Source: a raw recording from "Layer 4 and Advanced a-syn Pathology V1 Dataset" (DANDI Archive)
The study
Alpha-synuclein preformed fibrils, which seed Lewy-like aggregates, were injected into mouse primary visual cortex (V1), and neuronal calcium was imaged there in living mice 3-6 months later (layer 4) or, in another mouse line, 11-13 months later.

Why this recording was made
It is one of many, collected to follow V1 activity after injection; it was not chosen for what it shows. It is a spontaneous activity run of Scnn1a-Cre:GCaMP8s mouse 1087 at 5 months. The file does not say whether this mouse got fibrils or was a control. GCaMP8s, mainly in layer 4 excitatory neurons, brightens when they fire; it does not label aggregates. Left: two-photon fluorescence, fixed contrast. Right: same field, dF/F against each pixel's 30th percentile in this clip, black 0% to white +80%; fine speckle is noise and embossed edges are tissue motion. The clip is raw frames 1898-2497 of 3000 at 10 Hz, four averaged per frame (150 frames, 0.4 s apart, 0-59.6 s), so brief events are blurred. Frames were rigidly aligned and smoothed; bleaching is uncorrected. Spatial scale is not recorded; the view may be rotated or mirrored.

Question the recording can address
Which cells or regions change in fluorescence during this minute, when, and how are the changes distributed in space and time?

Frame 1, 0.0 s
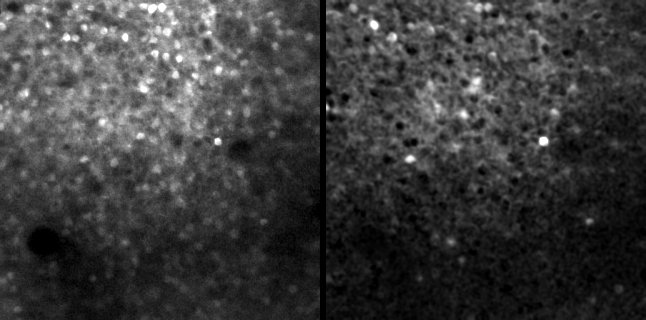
This is a sheet of mouse V1 in which mainly layer 4 excitatory neurons carry GCaMP8s. These cells receive thalamic visual input, excite one another and pass activity on, chiefly to layer 2/3, under the control of inhibitory neurons that are largely unlabelled here. Spikes open calcium channels, and the calcium that enters brightens the sensor. In a spontaneous run, firing reflects thalamic drive, recurrent excitation and brain state. The study asks whether alpha-synuclein seeding alters this activity, but this mouse's treatment is unknown and aggregates are not visible.

At the start, the network is in a moderately active state. A few scattered somata are well above baseline, most clearly one beside a dark, probably vascular, gap. The neuropil, the mesh of dendrites and axons, is also diffusely raised, by a little over 20% across the densely labelled region, suggesting shared synaptic input or many active processes, although uncorrected bleaching could inflate early values. Soma-sized dark spots within it are neurons that rise only about half as much as the mesh around them, and out-of-focus neuropil light could supply even that, so the raised neuropil does not mean every cell is firing. Many somata bright in raw fluorescence show little dF/F, so their brightness probably reflects indicator content or resting calcium. The weaker response in the dim region may reflect sparser labelling or poorer optical access rather than quieter neurons.

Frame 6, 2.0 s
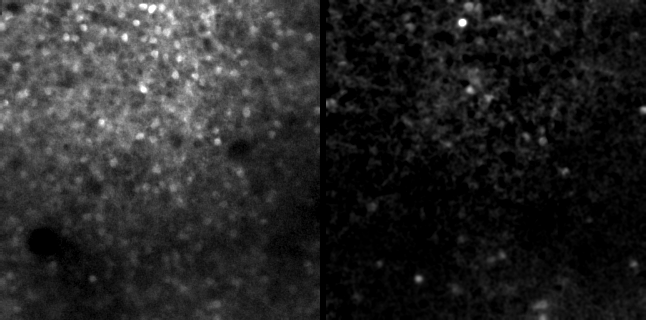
The network is coming down from its active state as the shared drive fades, while a changing handful of neurons keeps firing. The neuropil falls steadily over about 2 s to near baseline. GCaMP8s typically decays within a fraction of a second after spiking stops, so this slower decline probably follows waning synaptic input or brain state. Bleaching is now an unlikely explanation for the early elevation, because the clip starts about 190 s into the run and the loss is this quick.

Individual cells do not simply follow that decline. The neuron beside the vascular gap drops sharply by 0.8 s, as another in the densely labelled region switches on and stays bright through 2.0 s, suggesting sustained or repeated spiking. A central neuron brightens by 0.4 s, then fades. A few somata in the dim region also rise as the neuropil falls, so some neurons there are detectably active. This turnover suggests sparse, cell-specific firing beneath a common fluctuation.

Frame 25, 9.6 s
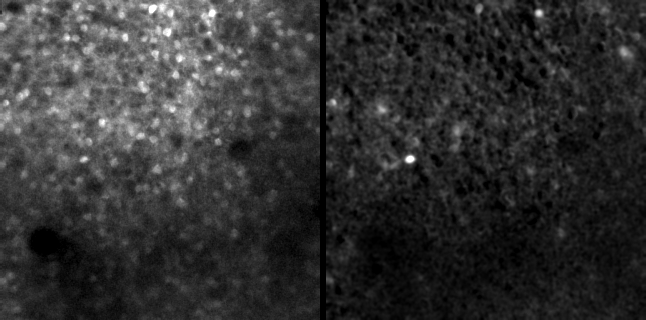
The network rebounds briefly, falls into its quietest state so far, then recovers unevenly. The neuropil is raised again at 2.8-3.2 s with a new set of somata, so the earlier decline was one swing of a fluctuation. By 4.4 s it has dropped sharply almost everywhere and stays low through 7.2 s, lowest near 5.6 s. It lifts at 8.4 s, sinks at 9.2 s and steps up at 9.6 s. Loss and return of shared excitatory drive, perhaps with changing brain state, would fit. Small sideways movement embosses some soma edges.

Individual neurons keep their own timing. The cell beside the vascular gap is bright at 4.4 s while its surroundings are quiet, so it is not merely reflecting neuropil. Near the edge of the dense region, a soma barely raised at 8.4 s climbs through 9.2 s, even as the neuropil falls, and becomes the brightest at 9.6 s, probably as a burst builds. Two others, toward the field's margins, remain raised from 7.2 to 9.6 s, suggesting repeated firing.

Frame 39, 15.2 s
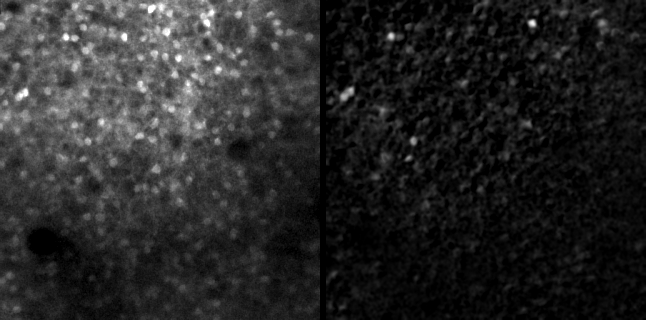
The network swings through several shared cycles while a local group of neurons fires in a staggered order. The neuropil dips at 10.8 s, rebounds at 11.2 s, stays raised over 12.0-13.2 s and sinks nearly everywhere by 14.4 s. Waxing and waning shared input, perhaps tied to brain state, would fit; the tissue also shifts sideways by a fraction of a soma width, which accounts for the embossing at 13.2 s.

The neuron that burst at 9.6 s stays bright to 10.4 s, fades by 11.6 s, then peaks again at 13.2 s, so it probably fired a second burst. Around it, one neighbour lights up at 10.0 s, another at 11.2 s and a third at 12.0 s. This could reflect recurrent excitation or common thalamic input; the timing cannot separate them. Two touching somata near the field's margin jump together at 11.2 s and stay raised to 15.2 s, one more steadily than the other, suggesting linked, repeated firing. A fine process leads away from the pair, probably a dendrite. Two other neurons reach a plateau from 14.0 s and hold it through the 14.4 s trough, so strong firing does not require high shared activity.

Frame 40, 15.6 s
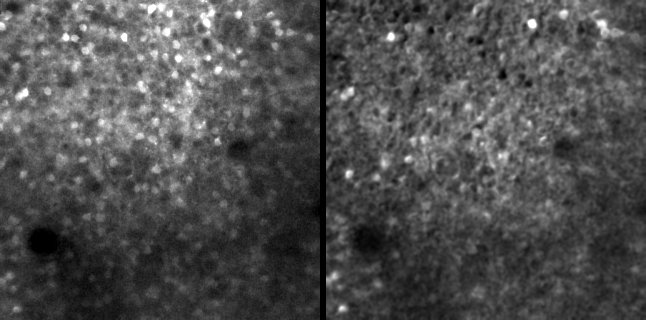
The network jumps from its quiet trough into a strong shared upswing within a single 0.4 s step. Neuropil fluorescence rises by about a quarter, across nearly the whole field and most strongly through the densely labelled region, as expected if a volley of common thalamic or recurrent input, perhaps with a change in arousal, reaches many cells at once. Somata stand out from the mesh only slightly more than before, so this is not a uniform gain in signal, which would have raised their contrast as much as the neuropil.

Movement is not a sufficient explanation. The embossing was already present at 15.2 s and is unchanged by the jump, and none of the dark-looking somata dims in raw fluorescence; they brighten less than the mesh around them. These cells are therefore not silenced, but most take little part in the upswing. A small focal shift could still add to it.

Some neurons are clearly recruited: one beyond the edge of the dense region, another near the field's margin and a small cluster at the opposite margin. Two cells already active at 15.2 s remain bright, while the touching pair stands out less, so individual firing still varies within the shared rise.

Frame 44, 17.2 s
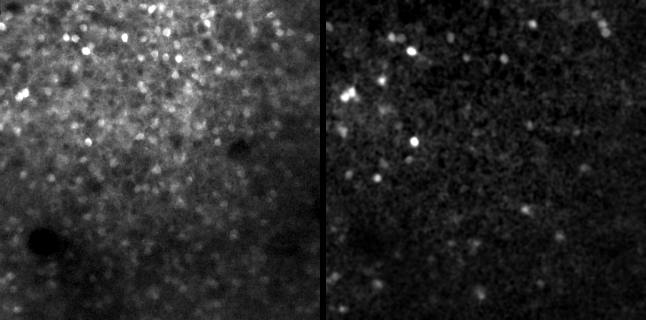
The shared upswing ebbs over about 1.6 s, and the network shifts from diffuse activity to strong firing in a few neurons. The neuropil steps down to near baseline by 17.2 s, suggesting waning common input. The dark-looking somata blend back into their surroundings as the mesh around them dims, as expected if they had taken little part in the rise; the tissue's sideways offset also settles.

During this decline, two neurons in the densely labelled region go from moderately raised at 16.4 s to among the brightest cells at 16.8 s, and stay bright at 17.2 s. Each probably fired a burst. A fine process beside one brightens with it at 16.8 s and is lost by 17.2 s, possibly a dendrite carrying a briefer calcium rise. A third neuron nearby switches on at 16.8 s, and the touching pair strengthens again, so late firing concentrates along one side of the field. This could reflect local recurrence or shared input. Two neurons prominent at 15.6 s fade meanwhile, continuing the turnover.

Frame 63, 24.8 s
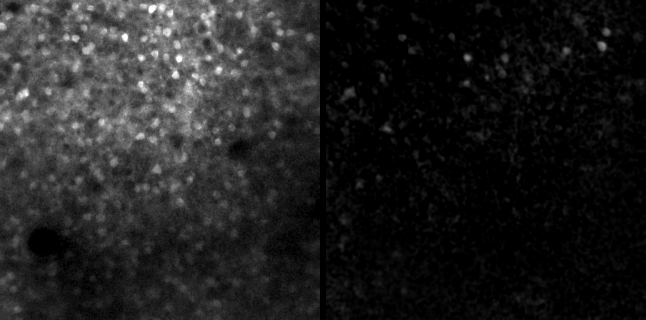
The network goes through a sharp trough and upswing, several weaker swings, and then sinks again toward baseline. The neuropil rises modestly to 18.8 s, collapses at 19.2 s and jumps to a peak at 19.6 s, strongest in the densely labelled region. It fades by 20.4-21.2 s, lifts again at 21.6-22.0 s and briefly at 24.4 s, and is at or below baseline across much of the field at 24.8 s. Rapid gain and withdrawal of common excitatory drive, perhaps with a change in brain state, would fit. Somata that look dark at 19.6 s are brightening less than the mesh around them rather than dimming.

The touching pair outlasts the upswing: it is intense from 19.6 to 21.6 s, then fades over several seconds. That is slow for GCaMP8s, so spiking probably tapers rather than stopping abruptly. A fine process beside it at 19.6 s, in the same place as before, may be an active dendrite. Two close neighbours elsewhere in the dense region also stay bright at 20.8 s. Earlier, one neuron beyond that region peaks alone at 18.4 s. By 24.8 s only a few somata remain modestly raised, mostly away from the pair, so the late activity has changed place.

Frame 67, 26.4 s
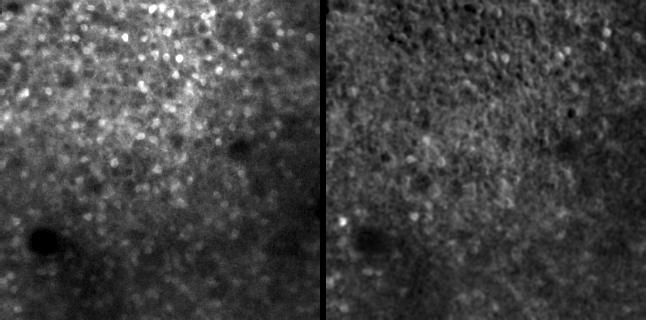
The network sinks to its lowest point yet at 26.0 s, then swings sharply upward within 0.4 s. The fall reaches even the dim region, and the following rise brightens neuropil across almost the whole field. As at 15.6 s, a volley of shared thalamic or recurrent input would fit, perhaps linked to arousal or movement by the mouse. Somata that look dark and embossed in the densely labelled region have brightened too, only less than the mesh, and the same cells remain recognisable, so a change in focus is unlikely to be the main cause, though a small one could add to the swing.

Sparse firing continues in the trough. A neuron at the field's margin switches on at 25.2 s and fades by 26.0 s, probably after a brief burst, while one in the dense region stays raised but weakens. At 26.4 s the neuron beside the large vascular gap becomes the brightest cell, and three central neurons, faintly raised at 25.6 s, stand out, suggesting recruitment beyond the neuropil rise.

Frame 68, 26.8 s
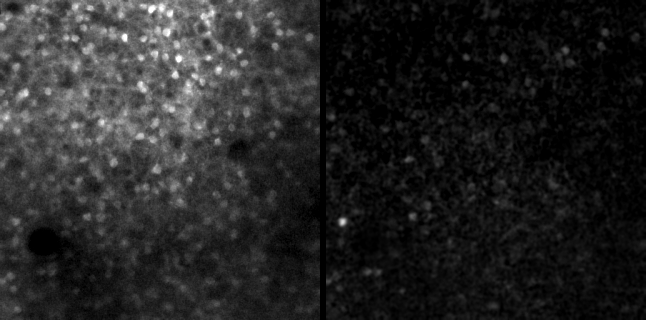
The network loses most of its upswing within 0.4 s, leaving a few neurons active. The neuropil falls across the dense and dim regions alike, shedding about 60% of the rise seen at 26.4 s and ending slightly above the 26.0 s trough. That is much faster than the 1.6 s ebb after 15.6 s, but it is what GCaMP8s, which decays within a few tenths of a second, would show after a very short volley of common input. The dark-looking somata lose their contrast as the mesh around them dims.

The neuron beside the large vascular gap stays bright while its surroundings go dark, so its calcium rise is its own, probably from continued spiking. Of the three central neurons, one remains modestly raised and the other two nearly merge with the background, which weakens the case that all three were recruited. Several somata in the dense region remain faintly raised, consistent with sparse firing or residual calcium.

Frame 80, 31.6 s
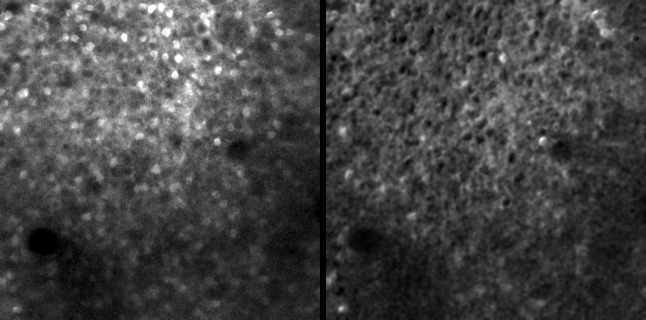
The network stays near baseline with one small rise at 28.8 s, then swings unstably: a trough at 29.2-29.6 s, partial recovery at 30.0 s, a longer and deeper trough at 30.4-31.2 s and a strong rise at 31.6 s. Synchronous loss and gain of excitatory drive would fit, since the swings reach even the dim region. At 31.6 s somata look dark while the neuropil brightens, but in raw fluorescence they brighten too, by less than the mesh. The embossing is already there through the 30.8-31.2 s trough, so sideways movement alone does not make the rise, although a small focal shift could add to it.

Sparse firing continues beneath these swings. The neuron beside the large vascular gap fades by 28.0 s, re-brightens at 28.8 s, probably with a second burst, and is still visible at 29.2 s. In the dense region, one neuron is raised repeatedly from 28.4 s; a close neighbour joins it at 30.0 s and is gone by 30.8 s, when another soma stands out. Such turnover suggests cell-specific bursts. A neuron beside the smaller gap is bright at 30.0 and 31.6 s but not 30.8 s, so it may be following the shared swings.

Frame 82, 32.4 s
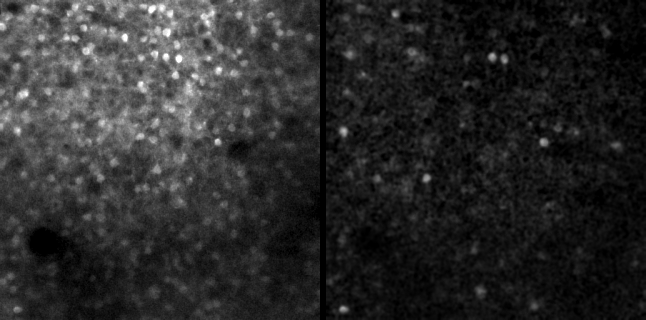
The network holds its shared upswing for one more step, then loses it and is left with sparse, sustained firing. The neuropil is almost as high at 32.0 s as at 31.6 s, although most of the embossing has gone, then falls to near baseline across both dense and dim regions by 32.4 s. The rise thus outlives the sideways offset, which favours shared input over movement as its main cause.

Two close neighbours in the dense region fire in overlapping but unequal ways. One is already raised at 31.6 s, while the other is not distinct until 32.0 s, when it becomes the brighter; by 32.4 s they are nearly matched. Local excitation or common input could link them, but the 0.4 s averaging and the tissue shift at 31.6 s leave the onset order uncertain. Another neuron, near the dense region's edge, also peaks at 32.0 s and then fades. The neuron beside the smaller gap dims but stays visible as the neuropil collapses, which supports genuine firing, as do two neurons at the field's margin.

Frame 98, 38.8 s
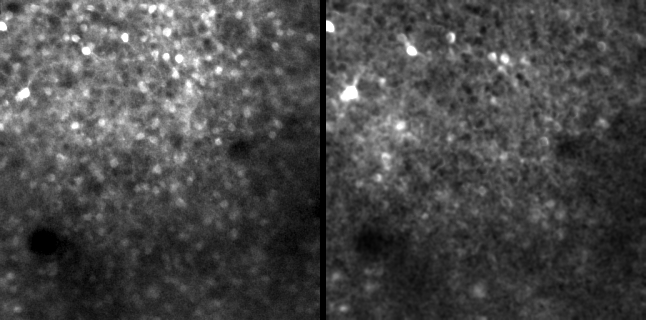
The network sinks through weakening swings into near-silence, then erupts into strong local firing. The neurons active at 32.4 s fade within about 0.4 s, but the two close neighbours in the dense region re-brighten at 34.0 and 36.0 s, so they probably burst again with weak neuropil rises. At 35.6 s that rise favours the middle and dim regions, and at 37.2 s almost every cell and process is at or below baseline.

The neuropil then surges from 38.0 s to a peak at 38.8 s, and three sources along one side of the dense region far outshine the rest, in raw fluorescence too. They probably fired intense bursts. The brightest is probably the touching pair, perhaps merged by its intensity. A process now extends clearly from it, where one was seen before, supporting the dendrite reading, and another reaches from a second neuron. Neuropil is also brightest on this side, as local recurrence or shared input would predict. Crescent-edged somata show that the tissue shifted slightly, which cannot explain such strong, selective brightening.

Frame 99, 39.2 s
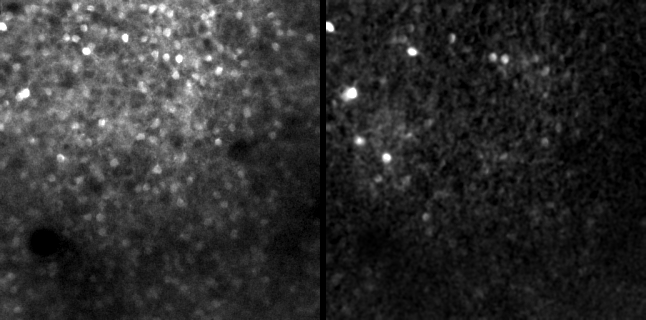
The network loses about half of its shared surge within 0.4 s, while strong firing persists along one side of the dense region. The neuropil falls in both dense and dim areas but stays slightly above baseline, a decline fast enough for a brief common input ending and GCaMP8s decaying. A faint neuropil patch remains near the active cells, as residual local input or active processes would predict.

The three brightest sources stay intense as their surroundings darken, confirming that their calcium rises are real. The brightest now shows a stronger and a weaker part, supporting the touching-pair reading. Its process shrinks to a stub and the other neuron's nearly vanishes, through faster dendritic calcium decay or a small change in focus.

Two neurons farther along this side now stand out, one barely visible before and the other only a faint crescent, probably through new bursts. A bright soma near them disappears, probably after a brief burst. Local recurrence could explain this turnover, but so could staggered common input.

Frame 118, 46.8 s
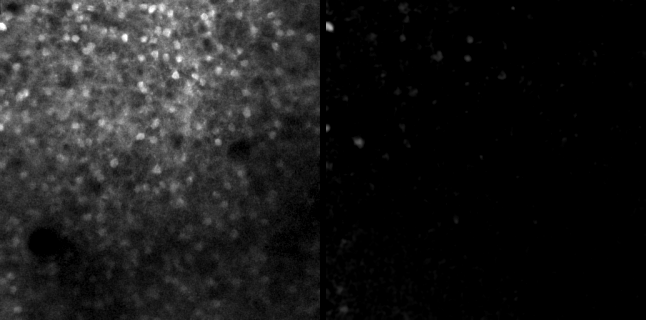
The network cools, re-engages the same side of the dense region, then falls nearly silent. The 39.2 s neurons dim sharply by 40.4 s. A brief neuropil rise at 40.8 s brings on one other neuron, and by 41.2-41.6 s the neuropil is at or below baseline almost everywhere. It rises again at 42.0 and 42.8 s and is still partly raised at 43.2 s, probably through shared input. At 44.0-44.4 s it stays raised mainly on the active side, as local recurrence or a local input would predict.

Neurons there fire again in a changing order. Two of the brightest at 39.2 s re-brighten at 42.8-43.2 s, but a close neighbour of one dominates that group at 44.4 s, while a cell at the very margin stays intensely bright from 43.2 to 45.6 s, suggesting sustained spiking. The two cells farther along also return at 44.4 s; one then fades while the other peaks at 45.2 s. Within the touching pair, the brighter member switches between 43.2 and 45.6 s, so the two can fire separately as well as together.

By 46.8 s only one of these neurons and cells at the margin clearly persist.

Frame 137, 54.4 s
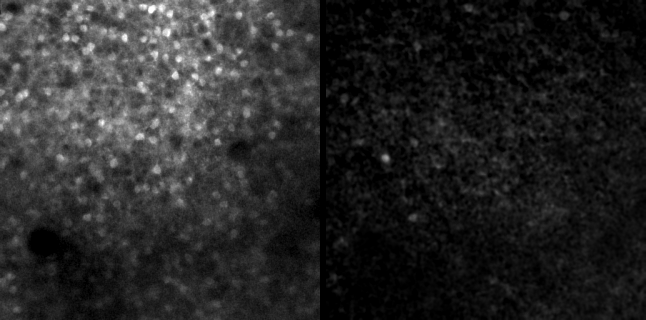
The network swings through three weak shared upswings separated by deep troughs, then concentrates strong firing in a few neurons. The neuropil rises across dense and dim regions at 48.0-48.4 s, falls to its lowest level yet at 50.0 s, lifts at 50.4 s, is quiet again by 51.2-52.0 s and rises at 52.8 s, before another deep trough at 53.6-54.0 s. Waxing and waning common input is plausible, though a small focal shift remains possible. These recoveries make bleaching an unlikely cause of the troughs.

The neuron that persisted at 46.8 s strengthens at 48.4 s, fades by 49.6 s, then re-brightens at 53.2 s. A neighbour, weakly raised at 50.4 s and lost at 52.0 s, becomes the brightest cell at 53.2 s, and a third joins them just after the neuropil peak. Streaked neuropil shows sideways movement then, but compact somata, two of them bright in raw fluorescence too, favour real bursts. By 54.4 s the neighbour alone clearly stays raised, probably through tapering spiking. Repeated recruitment on this side fits local recurrence or shared input.

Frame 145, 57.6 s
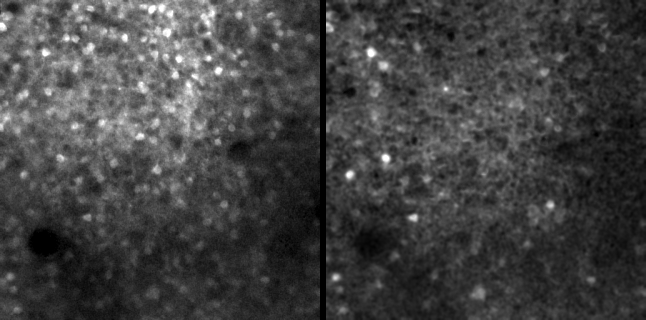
The network keeps firing strongly on the same side of the dense region, but the activity passes from one small group of neurons to another. The neuron that looked to be tapering at 54.4 s is intensely bright by 54.8 s and stays so through 56.4 s, so it resumed spiking. A neighbour joins it at 54.8 s, outlasts the neuropil drop at 55.6 s, then fades.

Farther along this side, one soma lights up at 56.0 s and an adjacent one nears it by 56.4 s. Branching processes light up with them while the neuropil is only modestly raised, probably dendrites filling with calcium as spikes propagate back into them. By 56.8 s these processes are lost but the somata remain, through faster dendritic decay or refocusing.

The neuropil collapses at 56.8 s and stays low at 57.2 s, while the active somata dim; both rebound by 57.6 s in one step, as a shared drive withdrawn and returned would produce. Another soma is bright only at the neuropil highs of 54.8 and 57.6 s, so it may be recruited by that drive.

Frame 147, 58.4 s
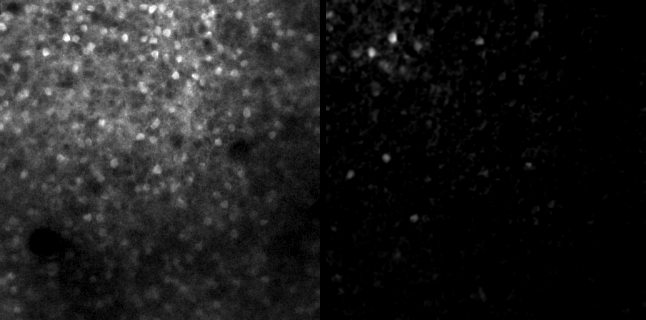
The network loses its shared activity in two quick steps, and strong firing shrinks to a small group at one end of the active side. The neuropil falls partway by 58.0 s, and by 58.4 s it is at or below baseline across dense and dim regions. Waning common input would fit. Many somata dim along with it, so those that look dark at 58.0 s are losing part of a shared signal, though a small focal shift could deepen the drop.

Within this decline, one neuron moves against the trend: it brightens in raw fluorescence from 57.6 s through 58.4 s, becoming one of the two most prominent cells, so it probably fired a burst. The other, the brightest at 57.6 s, fades but stays conspicuous, while a close neighbour fades faster. A faint neuropil patch remains around them, as residual local input or active processes would predict.

Farther along, three somata dim progressively but stay visible, as tapering spiking and calcium clearance would predict. Several margin and dim-region cells nearly vanish with the neuropil, so their earlier brightness was probably partly shared signal.

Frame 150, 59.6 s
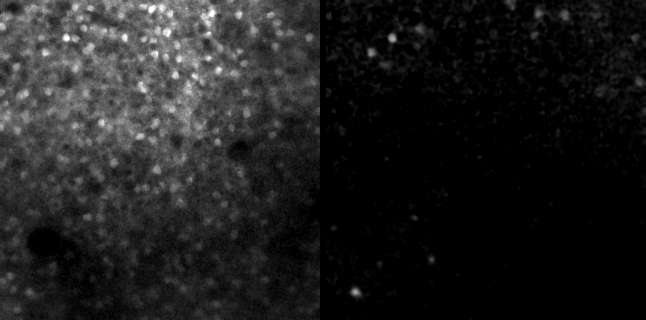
The network stays close to its trough, with only a weak, short-lived neuropil rise, while sparse firing continues and moves to other cells. The rise is faint and broad at 58.8 s, including the dim region, then retreats toward one margin by 59.2 s and almost disappears by 59.6 s. Weak shared input that fades unevenly could produce it, though a small tilt or drift of the tissue is not ruled out.

Of the two brightest neurons at 58.4 s, one stays raised throughout, probably through continued spiking. The other nearly vanishes by 59.2 s and returns at 59.6 s, in raw fluorescence too and while its surroundings darken, probably with a new burst. The three somata farther along fade almost completely, consistent with spiking having tapered or stopped. Beyond the large vascular gap, a neuron appears at 59.2 s and strengthens as its surroundings darken, supporting genuine firing. The clip thus ends with selective activity outlasting shared fluctuations.

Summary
Layer 4 excitatory neurons combine thalamic input with recurrent excitation under inhibitory control, and GCaMP8s reports the calcium that enters when they spike. Two patterns overlapped in this minute. Neuropil fluorescence rose and fell together across the field, often within 0.4 s: it was high at 0, 15.6, 19.6, 26.4, 31.6-32.0, 38.8 and 57.6 s, and low at 5.6, 26.0, 31.2, 37.2, 50.0 and 54.0 s. Waxing and waning common input, perhaps with brain state, is the likeliest cause. In mouse V1, stimulus-independent neuropil fluctuations are coherent over at least 200 µm and depend on brain state (PMC5519560). At the sharpest rises, somata that looked dark were brightening less than the mesh, not dimming, and the embossing came from small sideways shifts. Movement may add to the swings but does not explain them by itself.

Beneath these swings, a small, changing set of neurons fired on its own timing, often in the troughs. Strongly active cells were spread widely in the first half minute but fell almost entirely along one side of the densely labelled region in the second. Firing there passed between neighbours at 38.8-39.2, 42-46, 53-57 and 58.4 s, then shrank to a few scattered cells by 59.6 s.

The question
The movie answers this partly. Selective somatic changes are clear: the neuron beside the smaller vascular gap at 0, 4.4 and 32.0 s, a different one beside the large gap at 26.4 and 28.8 s, the staggered local group at 9.6-13.2 s, and the neurons along one side of the dense region at 11-24 s and again from 38.8 s. Neuropil changes are broad, share one time course across the field and are strongest in the dense region. Their neural origin is likely but not proved, because no reference signal, behaviour or electrical recording accompanies them. The weak signal in the dim region may reflect labelling or optical access. Averaging to 0.4 s hides spike order, and one minute from a mouse of unknown treatment says nothing about alpha-synuclein effects.

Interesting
1. Strong firing repeatedly returned to one side of the dense region, with different neighbours leading; some of the same cells, including the touching pair, were active at 11-24 s and again at 38.8-46 s. About half of the strongly active cells lay there in the first half (16 of 34) and nearly all in the second (17 of 20). This could be a recurrently coupled ensemble or a shared local input. I am fairly sure of the recurrence and unsure of the cause. The full 3000 frames would show whether it persists; holographic stimulation of single members, with thalamic axon imaging, could separate the two.

2. Neurons often fired during or through neuropil troughs (4.4, 14.4, 45.6, 58.4 s), suggesting that their output is partly independent of shared drive. I am confident for the brightest cells. Neuropil-corrected traces, with a calcium-independent reference fluorophore to exclude movement, would test it.

3. Processes beside active somata brightened transiently (16.8, 38.8, 56.0-56.4 s) and faded before the somata. One beside the touching pair reappeared in the same place at 11.2, 19.6 and 38.8 s, so it is probably a real dendrite of that pair. Backpropagating spikes with faster dendritic calcium decay could explain the timing, but a small refocus could mimic it, so confidence in the mechanism is low. Fast volumetric imaging of sparsely labelled cells, with motion tracking, would decide.

